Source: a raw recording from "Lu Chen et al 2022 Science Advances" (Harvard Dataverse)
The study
Six awake, head-fixed mice had calcium imaging and face video during air, heat or von Frey filament stimuli to the face, with whiskers intact or trimmed off. Other mice had fibre photometry. The authors' code scores stimuli, whisking and wiping.

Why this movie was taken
It is one of six sessions for C57 mouse c2h6, on a wheel, whiskers intact. Innocuous air puffs (up to 1 s) were hand-delivered to the whisker pad every 20-30 s; their times were not deposited, and the tool or a fingertip may enter the camera view. A one-photon miniscope images synapsin-GCaMP6f in layer 2/3 of barrel cortex, around the C2 barrel. Large left panel: smoothed local dF/F, brighter for more calcium, broad background changes subtracted (black = each pixel's 30th percentile, white = +5.5%); vessel outlines can come from motion or blood volume. Top right: raw fluorescence, same field, half size. Bottom right: mouse camera, gamma 0.6. The excerpt has 160 frames of 0.2 s (means of 4 at 20 Hz), 117.0-149.0 s of 11 min. Brain panels are rigidly motion-corrected. Whisk cycles are unresolved; camera sync is approximate, so sub-second lags are unreliable. Pixel size unknown. The excerpt was not chosen for its content.

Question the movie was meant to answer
Does local calcium signal in barrel cortex change during the session, where, and does any change accompany visible stimulation or face movement?

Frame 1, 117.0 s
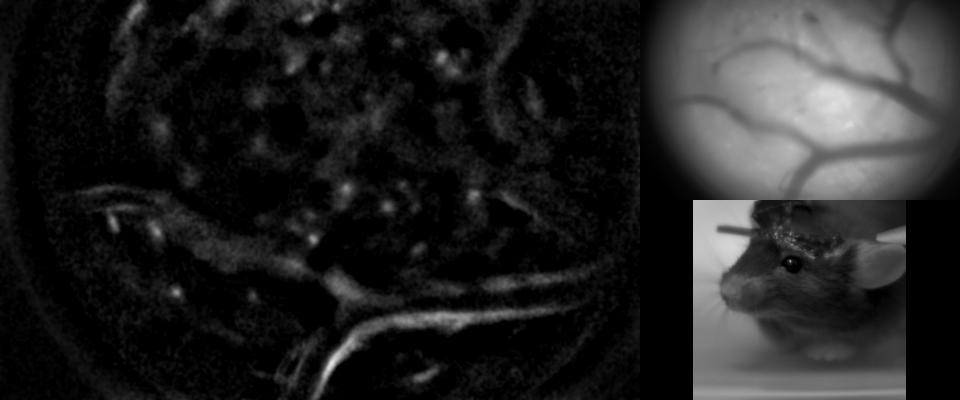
Layer 2/3 neurons in this awake mouse's barrel cortex receive whisker touch through a relay known from other work: trigeminal afferents fire when whiskers bend, brainstem and thalamus pass the signal on, and layer 4 drives layer 2/3, with each whisker weighted toward its own barrel. Whisking, locomotion and arousal also modulate these cells. Synapsin-GCaMP6f labels neurons broadly, so spiking that lets calcium in brightens a cell, and the signal fades over several hundred milliseconds or longer. The experiment asks whether gentle air on the whisker pad, or the face's own movement, recruits these neurons.

At present activity is sparse. Scattered compact spots between the vessels, most numerous in the central and upper cortex, are probably single active somata or small clusters, while most of the tissue sits near its baseline. The long bright bands follow the branching surface vessels, dark in raw fluorescence because blood absorbs light, so they more likely reflect vessel movement or blood volume than spiking. The mouse is alert-looking, eye open and ear raised, with its whiskers fanned in front of the snout and a forepaw beneath the chin. Nothing visibly touches the whisker pad; the pale tapered object behind the ear could be fixture or tool. One frame cannot distinguish rest from whisking.

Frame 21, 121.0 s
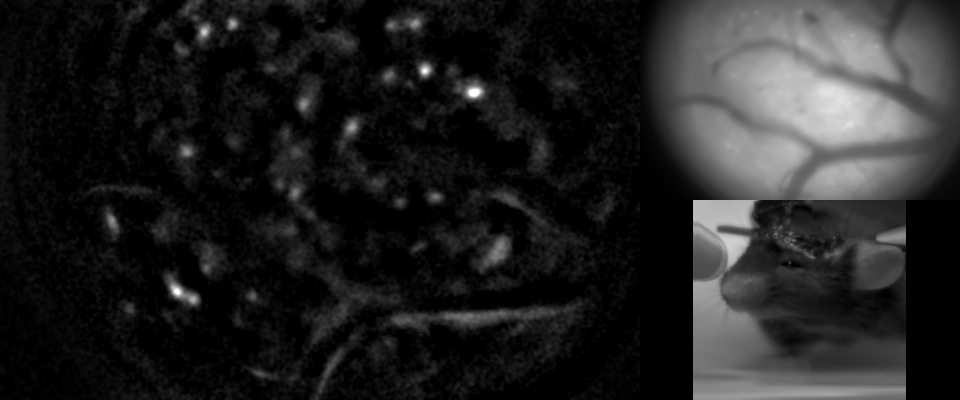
Layer 2/3 activity moves from one small set of neurons to another while the mouse walks, and the first recruits fire before any stimulus is in view. A central cell brightens from 117.4-117.6 s, peaks near 119 s and then fades, while others light up near the upper edge and in the lower-left cortex. The forepaws change place every few frames from the start, so locomotion with its accompanying whisking, spontaneous activity or arousal could be driving these cells; in other mice, running with whisking raises layer 2/3 activity more than whisking alone [PMC6565743].

A rounded object, probably the experimenter's fingertip or tool, edges into view at 119.2-119.4 s and lies just ahead of the snout by 120.4 s. Two upper-right cells then brighten by 120.6 s, before the eye narrows at 121.0 s. The object holds almost still over the last half second, so the squint fits an unseen puff or touch as well as a blink at something looming. Whisker input is plausible but unproven, since turnover was already under way and most tissue stays quiet. The vessel bands weaken, consistent with motion or changing blood volume. The object behind the ear stays put, so it is probably a fixture.

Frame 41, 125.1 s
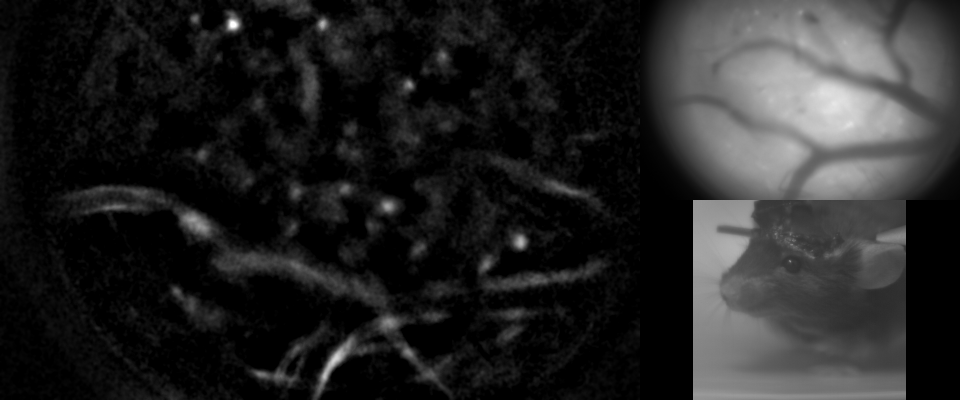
The mouse follows its squint with a whole-body flinch, yet layer 2/3 responds with turnover rather than added recruitment. The eye is shut by 121.2-121.4 s as the body and face blur and the object jerks away; by 121.6 s the ear is swept back and the eye is reopening, and it is open by 121.8-122.0 s. This looks like a true defensive reaction, which makes an effective puff or touch plausible. Even so, about 16 compact sources are lit just before it and about 16 a second later, and the number then sinks to about 11 by 123.5 s as the mouse walks on.

The two upper-right cells and the lower-left pair fade over about 2-3 s, as expected if their spiking stopped and calcium was cleared. An upper-left cell dims and then climbs again from about 123.4 s, a central cell brightens by 124.4 s and one on the right by 125.1 s, with no object at the snout. These later cells fit ongoing activity, locomotion or arousal at least as well as touch.

The vessels darken broadly from about 121.4 s, and raw fluorescence across the whole field falls by about a tenth between 121.6 and 123.2 s. That fits extra blood absorbing light, since blood volume rises with walking in other mice [PMC9010417], although rim changes show that displacement also contributes. The bands are bright again by 125.1 s, when a haze over the face hides whisker detail.

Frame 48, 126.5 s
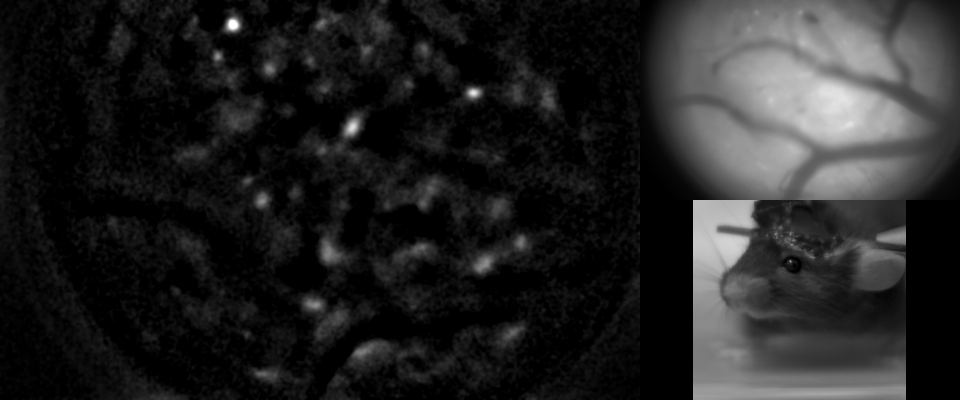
Layer 2/3 calls back two neurons that had already fired, rather than recruiting new ones. The upper-right cell that was lit around 120.6-121.4 s and the elongated central one that peaked near 119 s are faint at 125.1-125.3 s, distinct by 125.5 s and bright by 125.9 s; the first then dims while the second persists. Their return within about 5-7 s shows that the same cells can be drawn in repeatedly, with or without an object at the snout. The earlier central and right-hand cells fade, consistent with calcium clearance, but the upper-left cell stays bright, suggesting continued or repeated firing.

The pair rises before the vessel bands collapse at 125.5-125.9 s, so tissue displacement alone is a poor explanation. The bands turn dark by 126.5 s, again fitting movement-related shift or blood-volume change, and making the diffuse patches in the lower-right cortex doubtful as neural signal.

The haze peaks at 125.3 s and is gone by 125.5 s, so it was probably something passing close to the camera. Afterwards the eye is open, nothing visible touches the snout, and the whiskers sweep upward by 126.5 s. The mouse has been walking throughout, so locomotion, whisking or arousal could drive these cells, but an unseen puff near the haze cannot be excluded.

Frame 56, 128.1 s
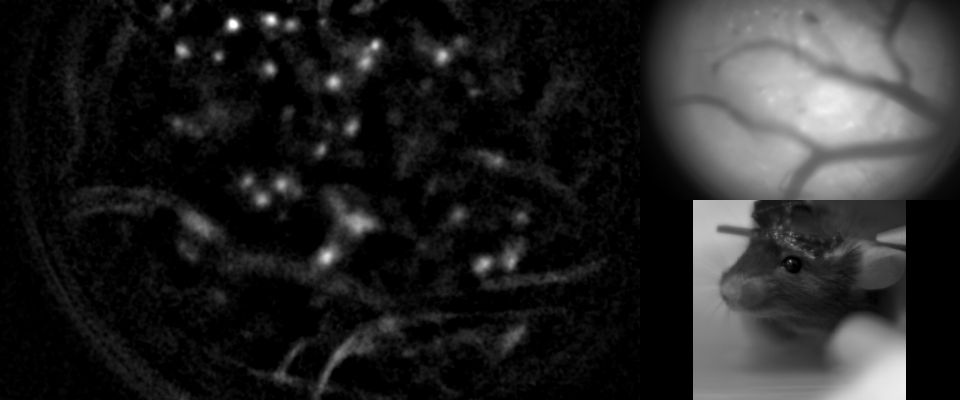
Layer 2/3 now shows its broadest recruitment so far, with neurons joining across the upper and central cortex instead of one small group replacing another. Lit sources climb from about 18 at 127.1 s to about 26 at 127.5 s and stay near that level. By 127.9-128.1 s, a cluster of three left of centre, several upper-central cells and one farther right are distinct, while the earlier upper-right cell fades and the elongated central cell dims.

The mouse was already walking before this rise, so the onset of stepping does not explain it. A blurred object, probably the experimenter's hand or tool, appears behind the jaw at 127.5 s, within a fraction of a second of the steepest rise, and something faintly shades the backdrop beyond the forehead at 126.7-126.9 s. The first cells precede the object's clear arrival, but by too little to separate its approach from locomotion, arousal or ongoing activity. The eye stays open, and no contact or puff is evident.

The vessels switch from dark to bright around 127.5-127.9 s, so a shift in focus may sharpen some cells. The opposite changes in neighbouring cells still suggest real spiking, but the central patch near the vessels is doubtful.

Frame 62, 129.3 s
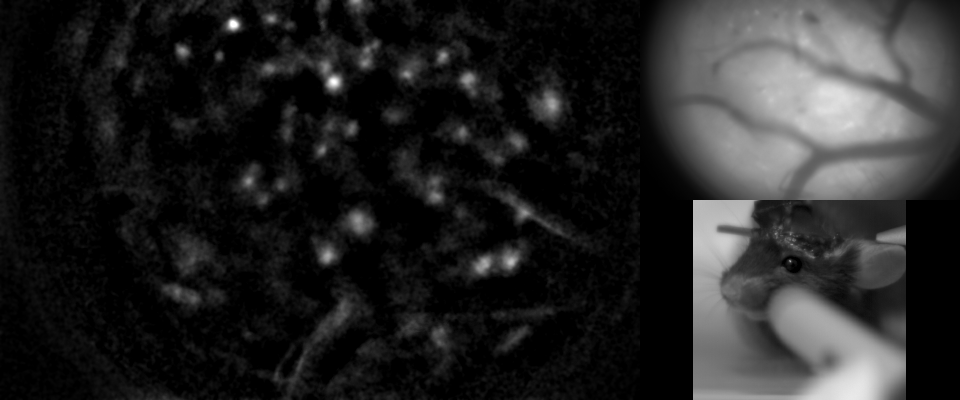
Layer 2/3 recruitment shifts toward the right of the field as cells lit earlier die down. The three-cell cluster left of centre and several upper cells fade over about a second, consistent with calcium clearance after spiking slows, while an upper-central neuron brightens by 128.5 s and, like the upper-left cell and lower-right pair, stays active. New right-hand spots emerge from about 128.9 s, and a broader one strengthens at 129.1-129.3 s, perhaps a deeper cell or small cluster.

The experimenter's finger or tool hovers below the jaw, draws back slightly at 128.9 s, then advances until it overlaps the cheek just behind the whisker pad. The latest recruits coincide with this approach, so touch or air on the whiskers could contribute, but some began earlier, contact is unproven, and the eye stays open.

The vessel bands fade from 128.7 s, while the central patch I doubted persists as a compact spot, making a neuronal source more likely.

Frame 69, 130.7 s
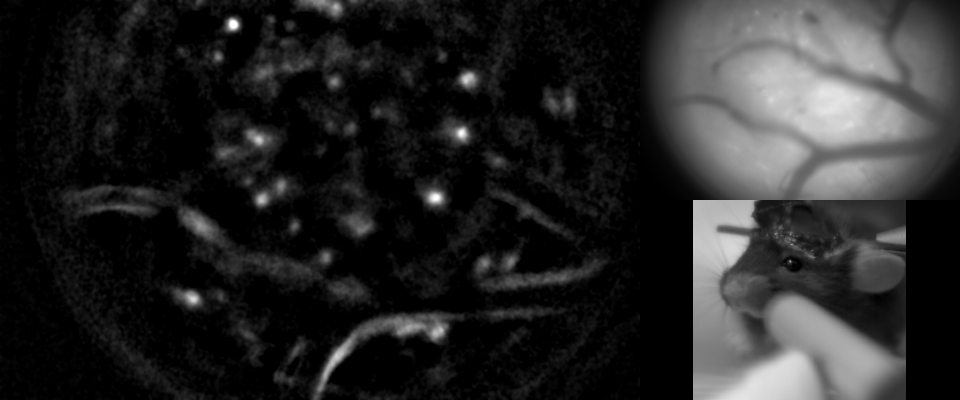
Layer 2/3 activity keeps about the same number of neurons but swaps some of them as the experimenter's finger or tool withdraws from the cheek and then returns. A cell right of centre strengthens from 129.5 s and is bright by 129.9 s, with its right-hand neighbour following; both stay lit, while the upper-central neuron and the lower-right pair decline. The first rise overlaps the withdrawal, so it could be a delayed response to the close approach, or ongoing firing. The upper-left cell remains active.

Vessel bands appear abruptly between 129.9 and 130.3 s, just as the broad right-hand source resolves into two spots. A focus or position shift probably contributes, supporting a small cluster over one deep cell, and makes the left-central and lower-left spots that stand out then less certain as new firing.

The object reaches the cheek again by 130.7 s, and a forepaw appears beneath the chin, but the eye stays open and the cortical pattern barely changes from 130.3 s. This second approach has therefore not yet evoked obvious broad recruitment; slow calcium signals could still follow.

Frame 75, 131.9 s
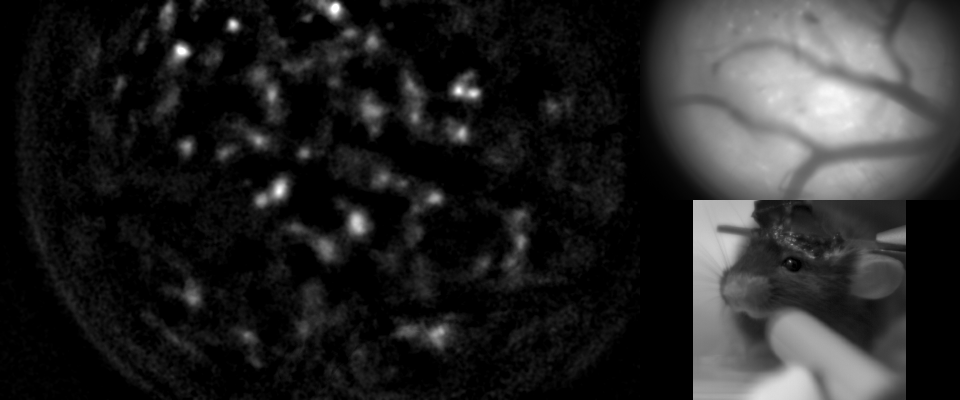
Layer 2/3 now shifts to its widest recruitment so far, from about 26 lit sources at 131.1 s to about 36 at 131.9 s, and this episode is the best candidate yet for a cortical response to an air puff. The eye begins to narrow at 131.1 s, is nearly shut at 131.3-131.5 s and is open again by 131.9 s while the finger or tool stays almost still at the cheek. That favours a sudden unseen puff over a blink at a looming object, though a spontaneous blink remains possible. It comes only 10 s after the flinch at 121 s, less than the usual 20-30 s between puffs, so the two are unlikely both to be scheduled puffs.

The left-central pair, central patch and an upper-edge cell strengthen from 131.1 s, too close to the blink to order. By 131.3-131.5 s a compact upper-right cluster and diffuse upper-central patches follow, then an upper-left neuron, bright by 131.9 s. Meanwhile the cell right of centre fades, so recruitment is not uniform.

Whisker afferents, the blink or arousal could each contribute. The vessel bands vanish over the same interval, so tissue shift or blood volume may shape the diffuse patches. The left-central spots I called uncertain now look more neuronal, because they brighten as the bands fade.

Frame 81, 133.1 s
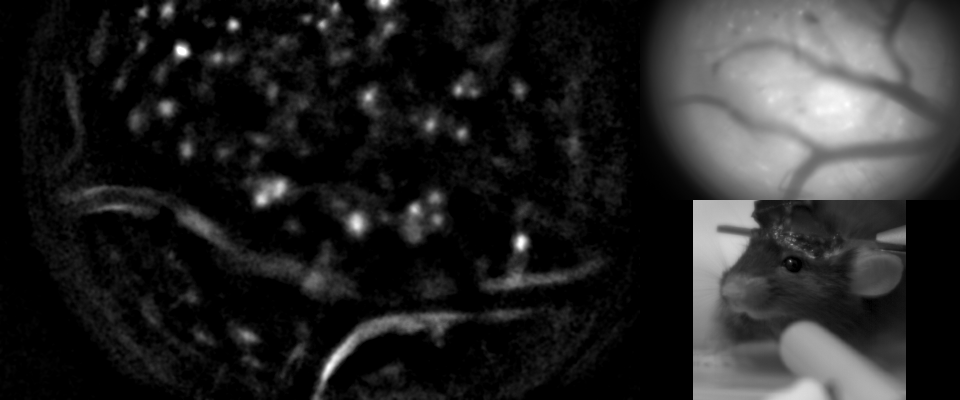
Layer 2/3's broad recruitment after the blink does not run down; some neurons fade while others replace them, and about 37-42 sources stay lit. The upper-right cluster holds until about 132.3 s and then dims by 132.5 s, a rise and fall of roughly a second that fits a brief burst of spiking followed by calcium clearance. The upper-left neuron, central cell and left-central pair remain bright, so they are probably still firing or firing repeatedly rather than following one event.

A right-hand cell beside the vessel, already rising at 131.9 s, keeps strengthening to 133.1 s, as does an elongated upper-central neuron. Two left-hand cells emerge by 132.7 s, and a hazy source right of centre resolves into about four spots by 133.1 s. Outlasting the blink by more than a second, this level fits repeated firing better than calcium left from one brief event. Vessel bands return from 132.1 s and are strong by 132.7 s, while diffuse upper patches shrink or sharpen, so refocusing or displacement could mimic some of the later recruits.

The eye stays open, and the finger or tool draws back from the cheek from about 132.7 s, after most changes began. Nothing visible marks another puff.

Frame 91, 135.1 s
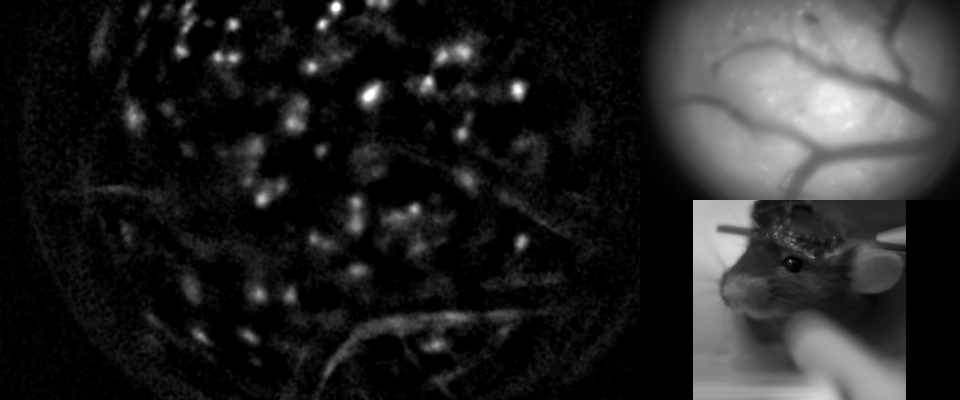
Layer 2/3 stays broadly active, with about 40 sources lit, as an upper-central group takes over from some cells left active after the blink and the finger or tool moves away. An elongated upper-central neuron, already lit since about 132.3 s, climbs gradually until about 134.3-134.7 s and then holds, suggesting repeated spiking rather than one brief burst. To its left, a diffuse source appears by 133.5-133.7 s and later resolves into two spots, and a small neighbour rises at 134.1 s and is fading by 135.1 s. An upper-right cell brightens over the same seconds, with others nearby joining by 134.7 s.

The central cell, left-central cluster and right-hand cell beside the vessel decline over a few seconds, and the upper-left neuron recruited at the blink dims, consistent with slower firing and calcium clearance. Its neighbour that has been lit since about 123 s stays on.

The vessel bands stay strong until about 134.5 s, so displacement poorly explains the first recruits. The bands collapse by 135.1 s, making new lower-left spots doubtful. The eye stays open, and the object returns below the jaw only at 135.1 s, so ongoing activity, locomotion, whisking or arousal fits better than this new approach.

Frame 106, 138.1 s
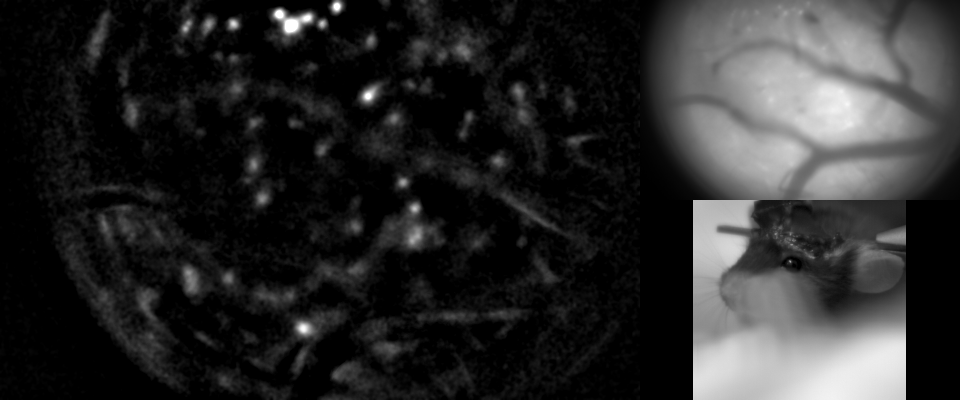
Layer 2/3 builds an intense group of neurons at the upper edge of the field while the rest of the pattern thins only slightly. One cell there emerges at about 135.5 s and is among the brightest by 136.3 s; close neighbours join by 137.1 s and stay lit through 138.1 s. This build-up suggests repeated spiking, perhaps in cells sharing input. It continues as the vessel bands strengthen at 137.1 s and weaken by 137.5 s, so displacement is a poor explanation. A lower-central cell climbs from about 136.5 s, while the left-central cluster and upper-right cells decline. Overall about 40-45 sources remain lit, the fullest level so far, though fewer of them are strong by 138 s.

The finger or tool reaches the jaw by 135.3 s and the cheek by 136.1 s, then eases back. The upper-edge rise falls within this approach, so touch or air on the whiskers could contribute, but the eye stays open and no puff or contact is evident. A blurred sweep, probably the tool and hand, crosses the jaw from 137.9 s and covers the lower face at 138.1 s, too late to start this recruitment.

The lower-left pair persists as the bands return at 136.1 s, so it looks more neuronal than I suggested.

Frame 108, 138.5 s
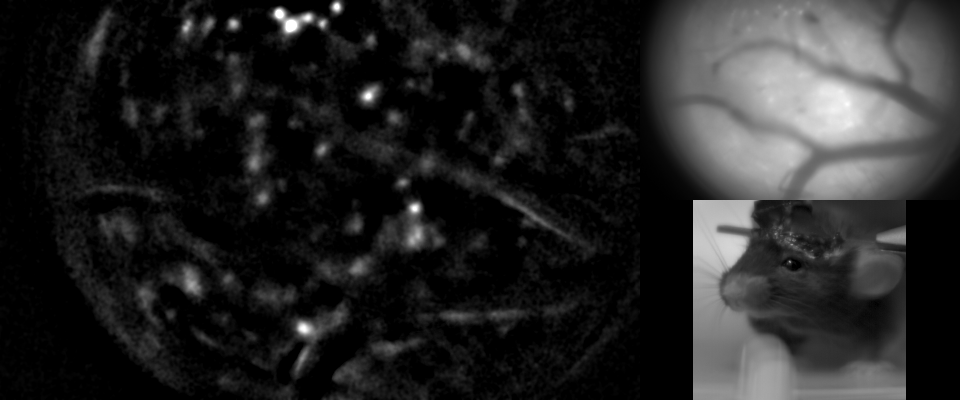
Layer 2/3 holds almost the same activity pattern as the experimenter's hand sweeps across the whisker pad and away from the lower face. The tight upper-edge group and the lower-central cell stay bright throughout, so these neurons are probably still firing or only beginning to clear calcium. The elongated upper-central cell dims slightly. A faint left-central source strengthens a little, but a nearby vessel band also sharpens, so this is weak evidence of new firing.

The sweep veils the snout and cheek at 138.1 s, drops below the snout by 138.3 s and leaves only a fingertip-like shape beneath the chin at 138.5 s. The eye narrows slightly at 138.5 s without closing, a hint that the pass was felt or seen, but contact cannot be confirmed. By the end the whiskers stand out in a wide, raised fan and the ear is blurred and shaded differently, suggesting that the mouse is moving its ear and perhaps whisking. The close pass has evoked no broad recruitment yet, though 0.4 s is too short to exclude a delayed calcium response.

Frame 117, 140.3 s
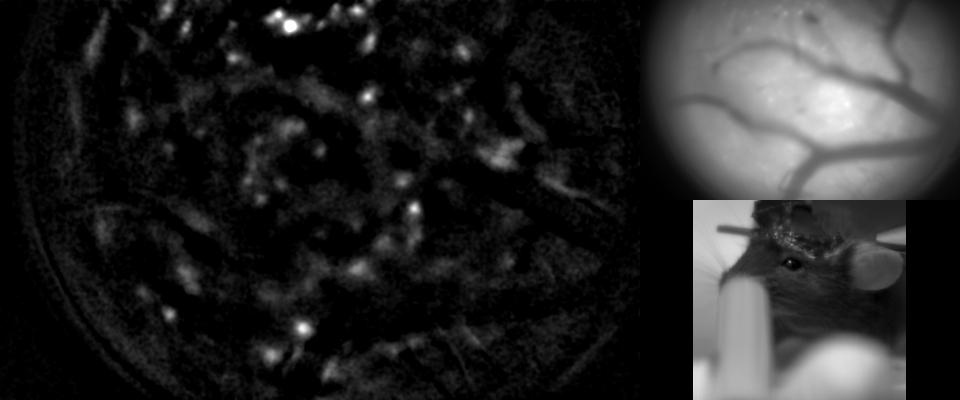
Layer 2/3 adds a few scattered neurons while the upper-edge group keeps firing, and the strongest whisker-pad approach so far has not yet produced broad recruitment. A lower-left cell emerges by 139.1 s, before the finger or tool reaches the lower snout around 139.5 s. A neighbour beside the lower-central neuron appears at about 139.3-139.5 s, too close to that arrival to order. Both persist to 140.3 s. The elongated upper-central cell declines until about 139.7 s, consistent with calcium clearance, and then brightens again by 140.3 s, so some renewed firing accompanies the approach.

The mouse's chest blurs and its ear turns at 138.7 s, so movement or arousal could drive the early recruits. By 140.3 s the object overlaps the whisker pad and the eye narrows slightly, perhaps the start of a squint at touch, air or looming; contact remains unproven.

The vessels turn largely dark by 139.1 s, then change again by 140.3 s, when diffuse central patches and a brighter source beside the right-hand vessel appear. These could reflect displacement or blood volume rather than spiking.

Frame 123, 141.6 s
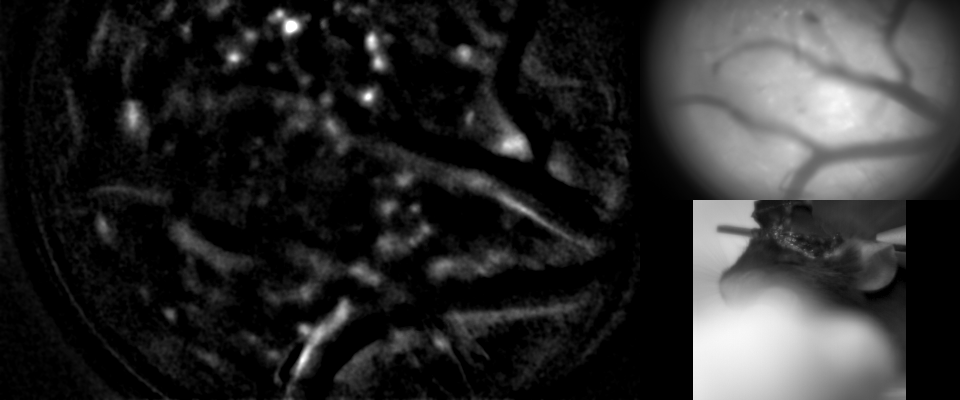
Layer 2/3 swaps neurons around a further eye closure, the third in this excerpt, without adding to the total. The eye narrows at 140.3-140.5 s and nearly shuts by 140.7-140.9 s while the tool stays almost still over the pad, favouring an air puff or touch over looming, though none is seen directly; the gap of about 20 s from the flinch at 121 s suits the puff schedule. From 140.3-140.7 s, upper-right and upper-central cells brighten and a ring of about five spots emerges right of centre, followed by a spot just left of the upper-central cells. These rises come before strong vessel bands, so spiking is likely, through whisker input, the blink or arousal.

About as many cells dim as brighten: the left-central and lower-central cells fade, while an upper-left neuron climbs through 141.6 s, perhaps firing repeatedly. Lit sources number about 40 before the closure and slip toward 30 by 141.6 s, and such turnover was already usual, so a stimulus response is possible but does not stand out.

The eye reopens at 141.2 s as the tool withdraws, then shuts again by 141.4 s. At 141.6 s the ear swings back, a blurred object, probably the hand, veils the face, and vessel bands surge. Displacement or blood volume now makes the wedge beside the right-hand vessel, and the ring's apparent fading, hard to interpret.

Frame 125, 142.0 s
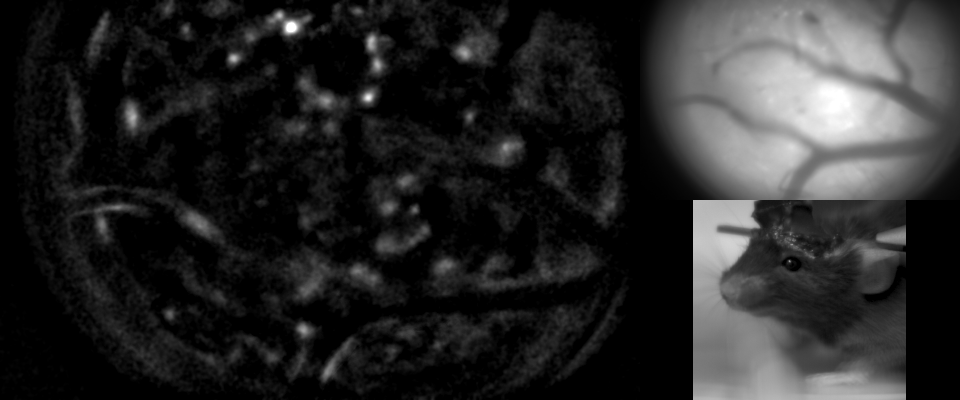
Layer 2/3 loses part of its pattern but keeps its brightest neurons as the mouse reopens its eye, so the end of this facial reaction brings no new broad recruitment. The eye is shut at 141.6 s, partly open at 141.8 s and wide open at 142.0 s while the blurred object clears the face and the ear stays swept back. A tool tip trails below the chin at 142.0 s, so the object was the experimenter's hand and tool rather than a forepaw wipe.

The upper-edge and upper-right cells barely dim in 0.4 s, which fits either continued firing or slow calcium clearance, while many weaker sources drop out. Raw fluorescence across the whole field jumps by about a tenth at the same moment, which the local signal subtracts; this could be shared neuropil calcium, movement or blood volume, and it warns that some of the apparent loss may not be silence.

The ring right of centre persists as the nearby vessel bands collapse, so it looks neuronal, and the fading I suspected was probably displacement. The wedge beside the right-hand vessel shrinks to a dimmer round source, perhaps one neuron or a small cluster that vessel movement had exaggerated. An upper-central patch becomes more compact, but bands now sharpen on the left, so tissue shift could explain that.

